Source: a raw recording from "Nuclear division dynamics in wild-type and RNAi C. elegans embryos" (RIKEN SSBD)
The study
A collection of 3D time-lapse recordings of early C. elegans embryos, either wild type or with one gene silenced by RNAi, made to measure nuclear division dynamics.

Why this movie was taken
It is one recording of many, here an embryo after RNAi of pal-1 (C38D4.6). The collection has a second pal-1 recording and wild-type (N2) ones for comparison. This one was not chosen for what it shows and may be uneventful. Imaging is label-free DIC: there is no fluorescent marker, and grey levels reflect optical relief, not the amount of any molecule. The six panels are six focal planes of the same embryo, 3.5 µm apart, in reading order (top left to bottom right), so a nucleus can pass from one panel to the next. 180 frames, 40 s apart, from 0 to 119.3 min; time since fertilisation is not recorded. Scale 0.158 µm per pixel. Anterior is not marked. Each frame was shrunk and divided by its median brightness, so overall brightness changes cannot be interpreted. 23 frames are missing and black; these are gaps in the copy, not events.

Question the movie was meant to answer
When, where and in what order do nuclei divide in this embryo after pal-1 RNAi, and does this differ from wild type?

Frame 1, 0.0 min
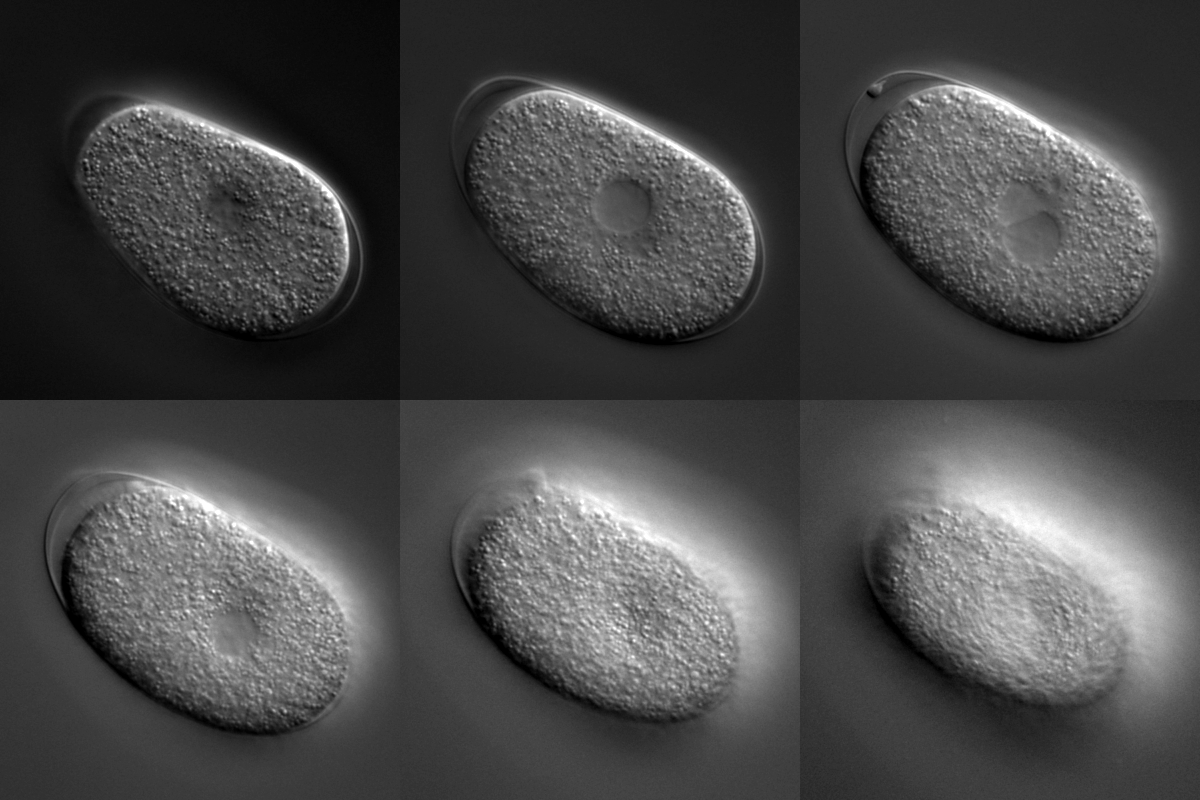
This is a one-cell *C. elegans* embryo inside its eggshell, with egg and sperm pronuclei pressed together but still separate. Both pronuclei exclude the refractile yolk and lipid granules packing the cytoplasm, so they appear as smooth discs. One is clearest in the second plane, the other in the third and fourth, and a distinct boundary separates them in the third, so they meet obliquely in depth.

A small body in the gap at one pole is probably a polar body, suggesting that end is anterior. The pair lies near mid-cell, slightly toward the opposite end. In wild type, dynein and microtubules bring the pronuclei together in the posterior half, then centre and rotate the pair with its centrosomes. This embryo is probably in that centration phase. The envelopes look intact and I see no spindle or furrow, so the first mitosis has not visibly begun.

Normally PAR polarity next displaces the spindle, yielding a larger AB and smaller P1, whose descendants divide on different clocks. pal-1 encodes a Caudal-type homeodomain protein; its maternal mRNA is translated in posterior blastomeres from about the four-cell stage, specifying C and D fates. I therefore expect near-normal first cleavages, with any timing differences later in the posterior lineages. Knockdown strength cannot be judged here.

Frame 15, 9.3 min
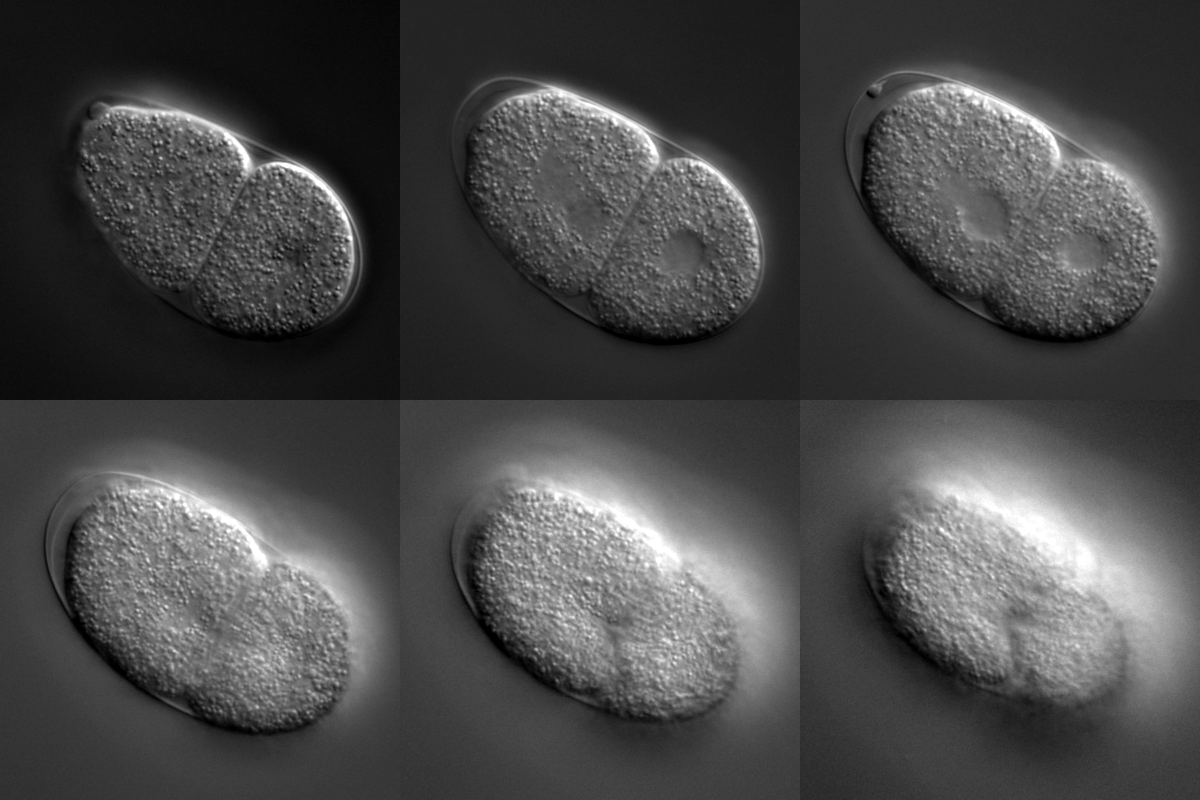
The zygote has completed its first mitosis and divided unequally. The pronuclear envelopes broke down within the first 2 min: by 2.0 min one irregular clear patch replaced the two discs, by 2.7 min it was stretching along the long axis, and by 4.0 min it was a long spindle, probably in anaphase. A furrow cut in from one side by 5.3 min and from both by 6.0 min, when two granule-poor spindle-pole regions lay far apart, the posterior one flattened across the axis. The actomyosin ring had probably been positioned by cues from the midzone and asters of a posteriorly displaced spindle. By 8.0 min a membrane separated the daughters and nuclei were reforming; by 9.3 min both are clear, yolk-free discs, so both cells are in early interphase.

The larger cell lies beside the presumed polar body, which supports calling that end anterior and the cells AB and P1. AB's nucleus remains near the new boundary, with a clear zone on its anterior side that is probably the remnant of the large mitotic aster.

The clearing left by the pronuclei had turned onto the long axis by the time the spindle formed, so centration and rotation were finished almost as soon as the recording began. Polarity and cleavage look normal, as expected before zygotic PAL-1 function.

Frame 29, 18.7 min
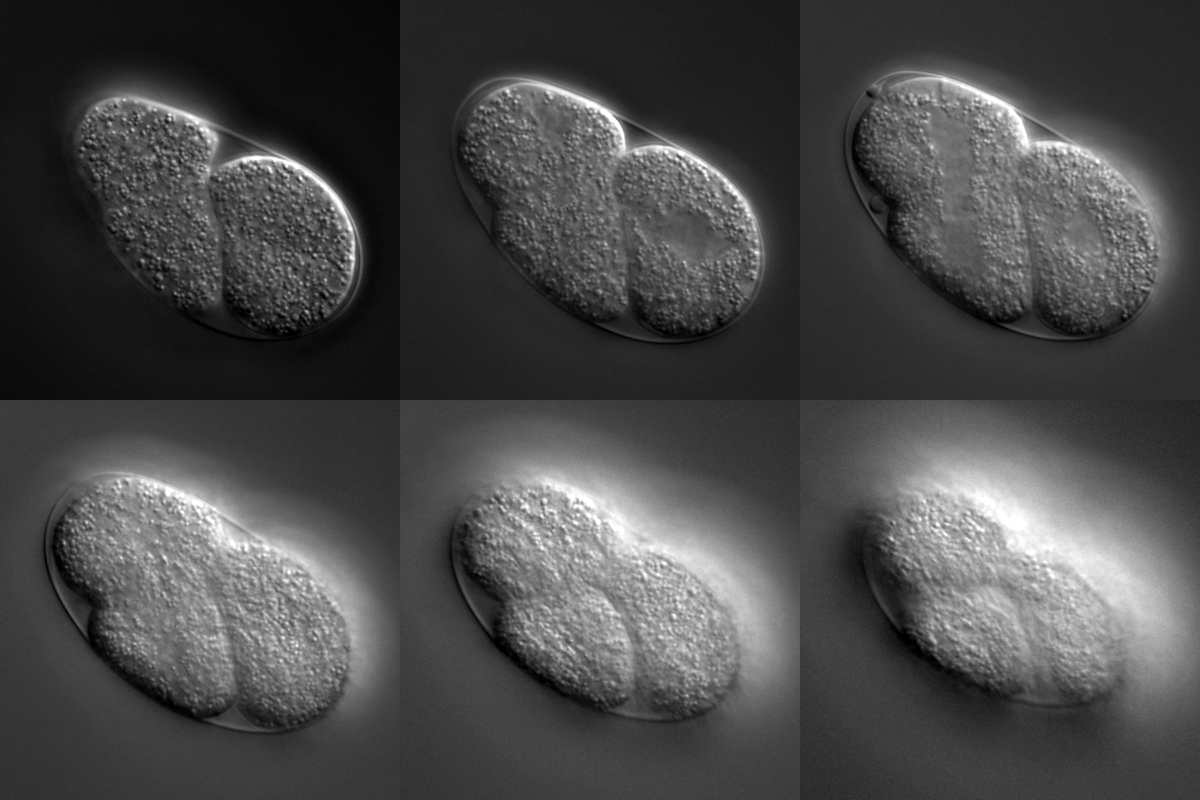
AB has entered mitosis ahead of P1 and is now dividing. AB's nucleus first moved from the daughter boundary to the cell centre and enlarged (9.3–12.7 min). It was still intact at 14.0 min but gone by 17.3 min, when P1's nucleus remained a clear disc, so AB's envelope broke down in that window. By 18.7 min, a long granule-poor band probably marks AB's late-anaphase spindle. A furrow has cut in from its anterior side, and two daughters already look separated in the deeper planes. The band lies oblique to the embryo's long axis, probably because the elongating AB skews within the eggshell.

P1's disc has become a diamond drawn out roughly anterior–posterior, suggesting envelope breakdown and early spindle assembly. That orientation fits the centrosome rotation known in P1.

In wild type, P1 lags AB by about 2–3 min, attributed to PLK-1/CDC-25 enrichment in AB and stronger checkpoint signalling in P1. This order looks normal, as expected before PAL-1 acts.

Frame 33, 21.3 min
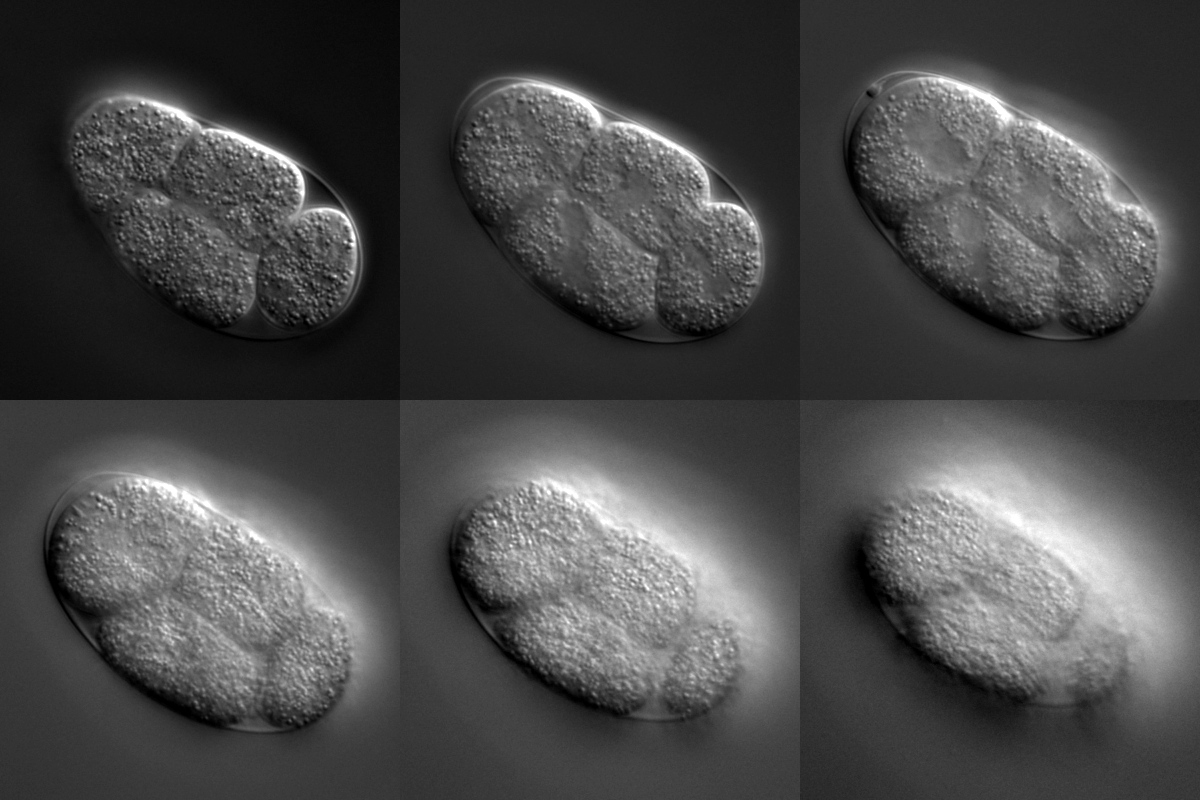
P1 has followed AB through mitosis, taking the embryo to an essentially four-cell state. The AB furrow deepened from one side at 19.3 min until a boundary separated the daughters by 20.0 min. Meanwhile P1's granule-poor spindle region stretched along the long axis, consistent with anaphase. By 21.3 min P1 has split into a larger EMS and a smaller posterior P2. A clear strip still runs between them in the middle planes, so cytokinesis may be incomplete there. Furrowing in P1 trails AB by roughly 2–3 min, as in wild type.

Skewing of the AB spindle has let one daughter slide posteriorly along the eggshell. This cell, now touching P2, is therefore ABp and marks the dorsal side; EMS lies opposite, and ABa fills the anterior end. In wild type, P2 uses this contact to signal to ABp through APX-1 and GLP-1/Notch. Clear zones in ABa and ABp probably contain re-forming nuclei.

Nothing yet departs from normal; PAL-1 acts after this stage.

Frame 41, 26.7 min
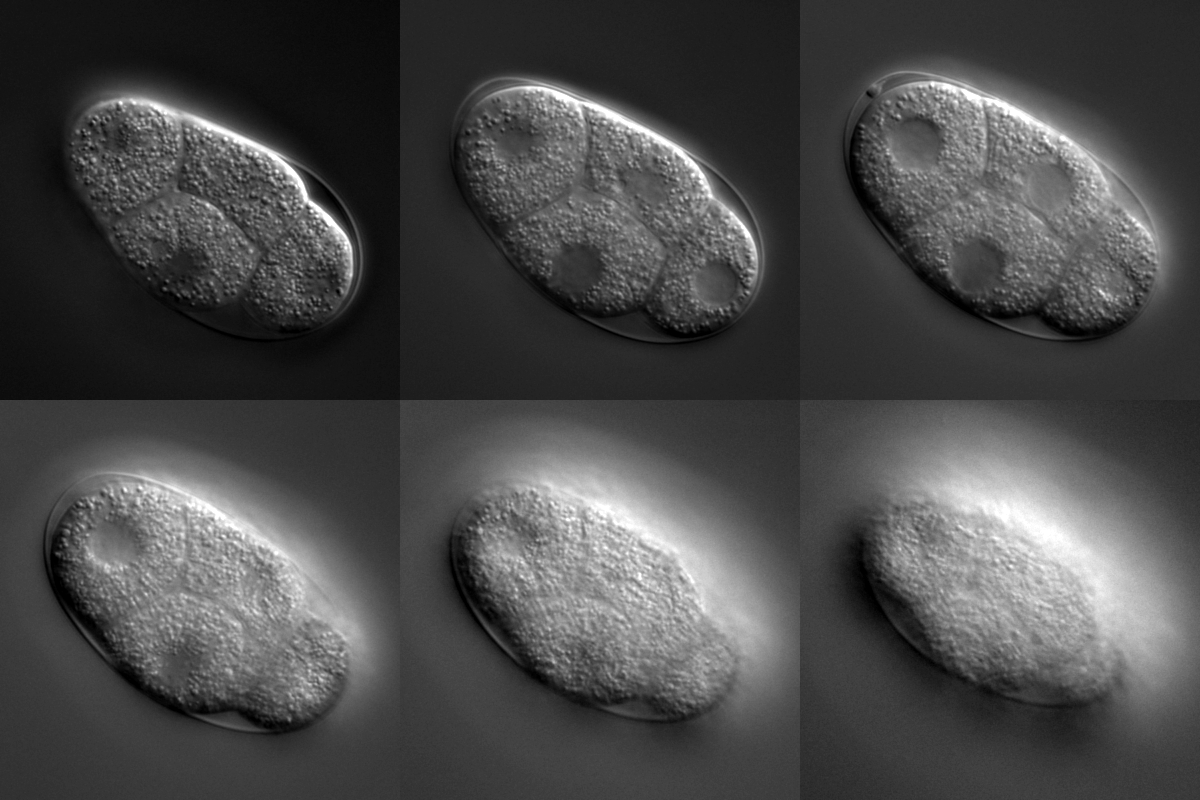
All four cells have left mitosis and rebuilt their nuclei, so the embryo is now in four-cell interphase. Yolk-free nuclear discs are distinct in ABa, ABp and P2 by 23.3 min; EMS shows only a diffuse, irregular clearing then, and its disc follows by about 24.7 min in the same middle planes. The re-formed envelopes are probably importing protein as the nuclei swell. In wild type these early cycles have no gap phases, so DNA replication is probably already under way, unseen by DIC.

The clear strip between EMS and P2 has gone and a boundary separates them, so cytokinesis looks complete. The cells have also relaxed from mitotic rounding: their contacts straighten, and the cleft between EMS and P2 largely fills as P2 presses against EMS. Falling cortical tension and cadherin adhesion probably drive this, broadening contacts used for signalling such as P2 to EMS.

All four envelopes look intact. PAL-1 normally begins accumulating in EMS and P2 at this stage, but no effect of its loss is visible.

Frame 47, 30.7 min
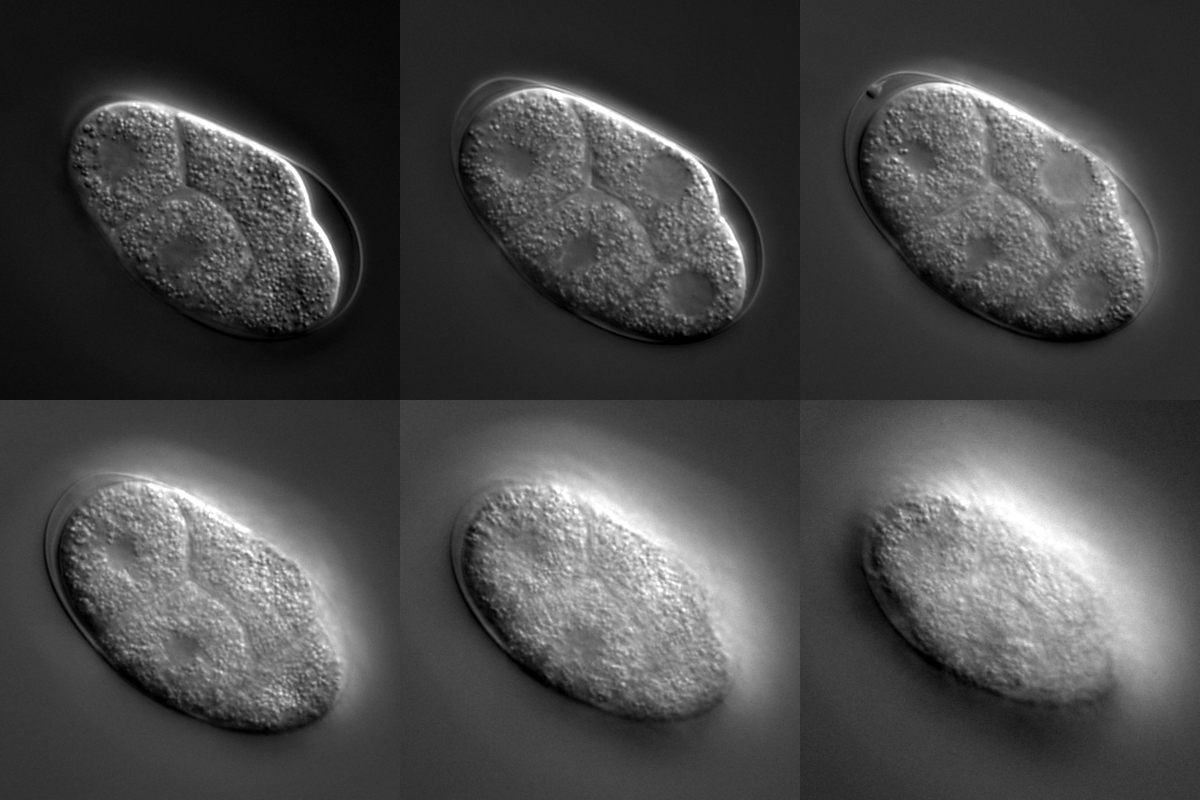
ABa and ABp have entered mitosis almost together, while EMS and P2 still have intact nuclei. The two AB nuclei were full, smooth discs until about 28.7 min, then lost their outlines, and by 30.7 min each is a smaller, irregular clear patch that granules are invading. Both envelopes therefore probably broke down around 29–30 min, and spindles are probably assembling, though none is resolved. This is roughly 12–16 min after AB's own breakdown. The near-synchrony supports identifying these cells as AB sisters, with EMS the cell whose nucleus re-formed late.

ABa and ABp have also rounded, and ABp's border now bulges into its neighbours, consistent with rising actomyosin tension in mitosis. P2 has meanwhile shifted against ABp, closing their outer cleft, while its notch with EMS persists.

EMS's nucleus has enlarged and become clearer, suggesting continued import before mitosis. In wild type the AB daughters also go first, then EMS, then P2, so no pal-1 effect on order is apparent.

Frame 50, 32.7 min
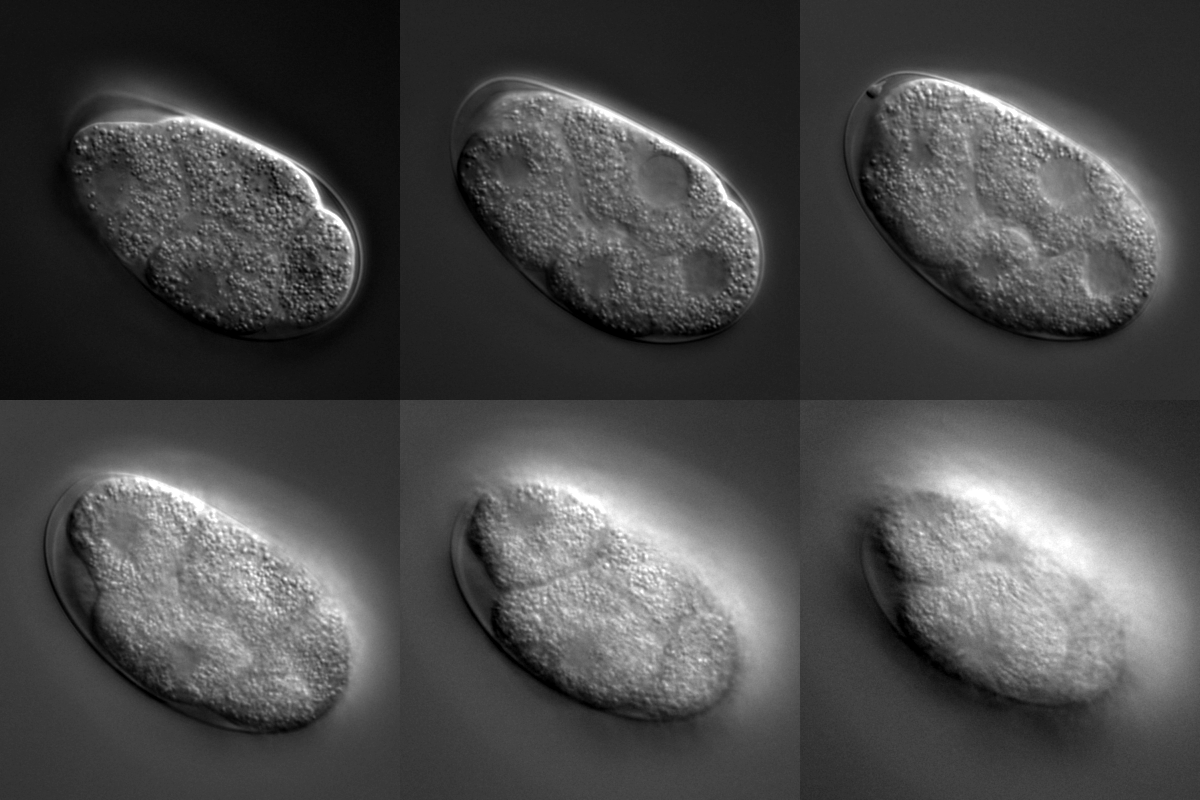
ABa and ABp are dividing together, apparently along the optical axis, which at this stage is the left–right axis. Each had a single irregular clear patch at 30.7 min. By 32.7 min each has clear regions in the shallow and deep planes, with more granular cytoplasm between in ABa, so the spindle poles or chromatin have probably separated in late anaphase or telophase. Any new sister boundary would lie nearly parallel to the focal planes, so cytokinesis cannot be judged complete.

The prospective daughters are also skewing. In the deepest planes the ABa–ABp boundary tilts and ABp's half reaches farther anteriorly than its shallow half, while a cleft opens against the eggshell. In wild type, chiral actomyosin flow skews these divisions, placing the left daughters anteriorly. This could match if the deep side is left, but the direction of focus is unstated.

The EMS and P2 nuclei remain intact discs, and P2 has been displaced into the posterior eggshell space, probably by these shape changes. Order still looks normal.

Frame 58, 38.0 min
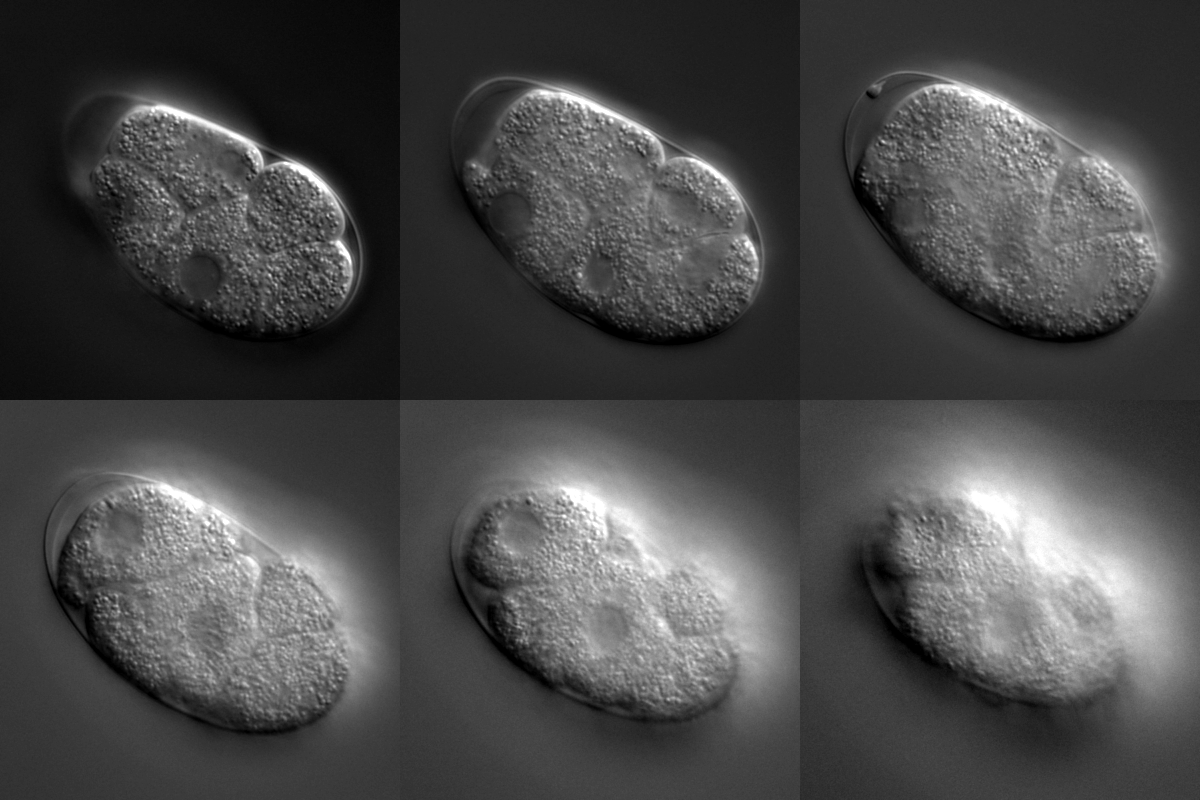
EMS has now divided into MS and E, while P2 is entering mitosis, giving an essentially seven-cell embryo. EMS's nucleus lost its round outline between 32.7 and 34.7 min, leaving an elongated clear zone, probably its spindle. A furrow notched its ventral surface by 36.0 min, and by 38.0 min a boundary separates anterior MS from E, which lies against P2. In wild type, Wnt and MES-1/SRC-1 signals from P2 align this spindle and, with Wnt, specify E. The normal orientation suggests that alignment cues work here, but fate cannot be read from DIC.

P2's nucleus was still a disc at 36.0 min but is a diffuse, irregular clear area by 38.0 min, so its envelope has probably broken down.

The four AB granddaughters have rebuilt nuclei at different depths, confirming the divisions along the optical axis. The deep ABa daughter sits farther anterior than its sister, consistent with chiral skew.

The order AB daughters, EMS, P2 is as in wild type. P2's daughter C is where PAL-1 loss should first matter.

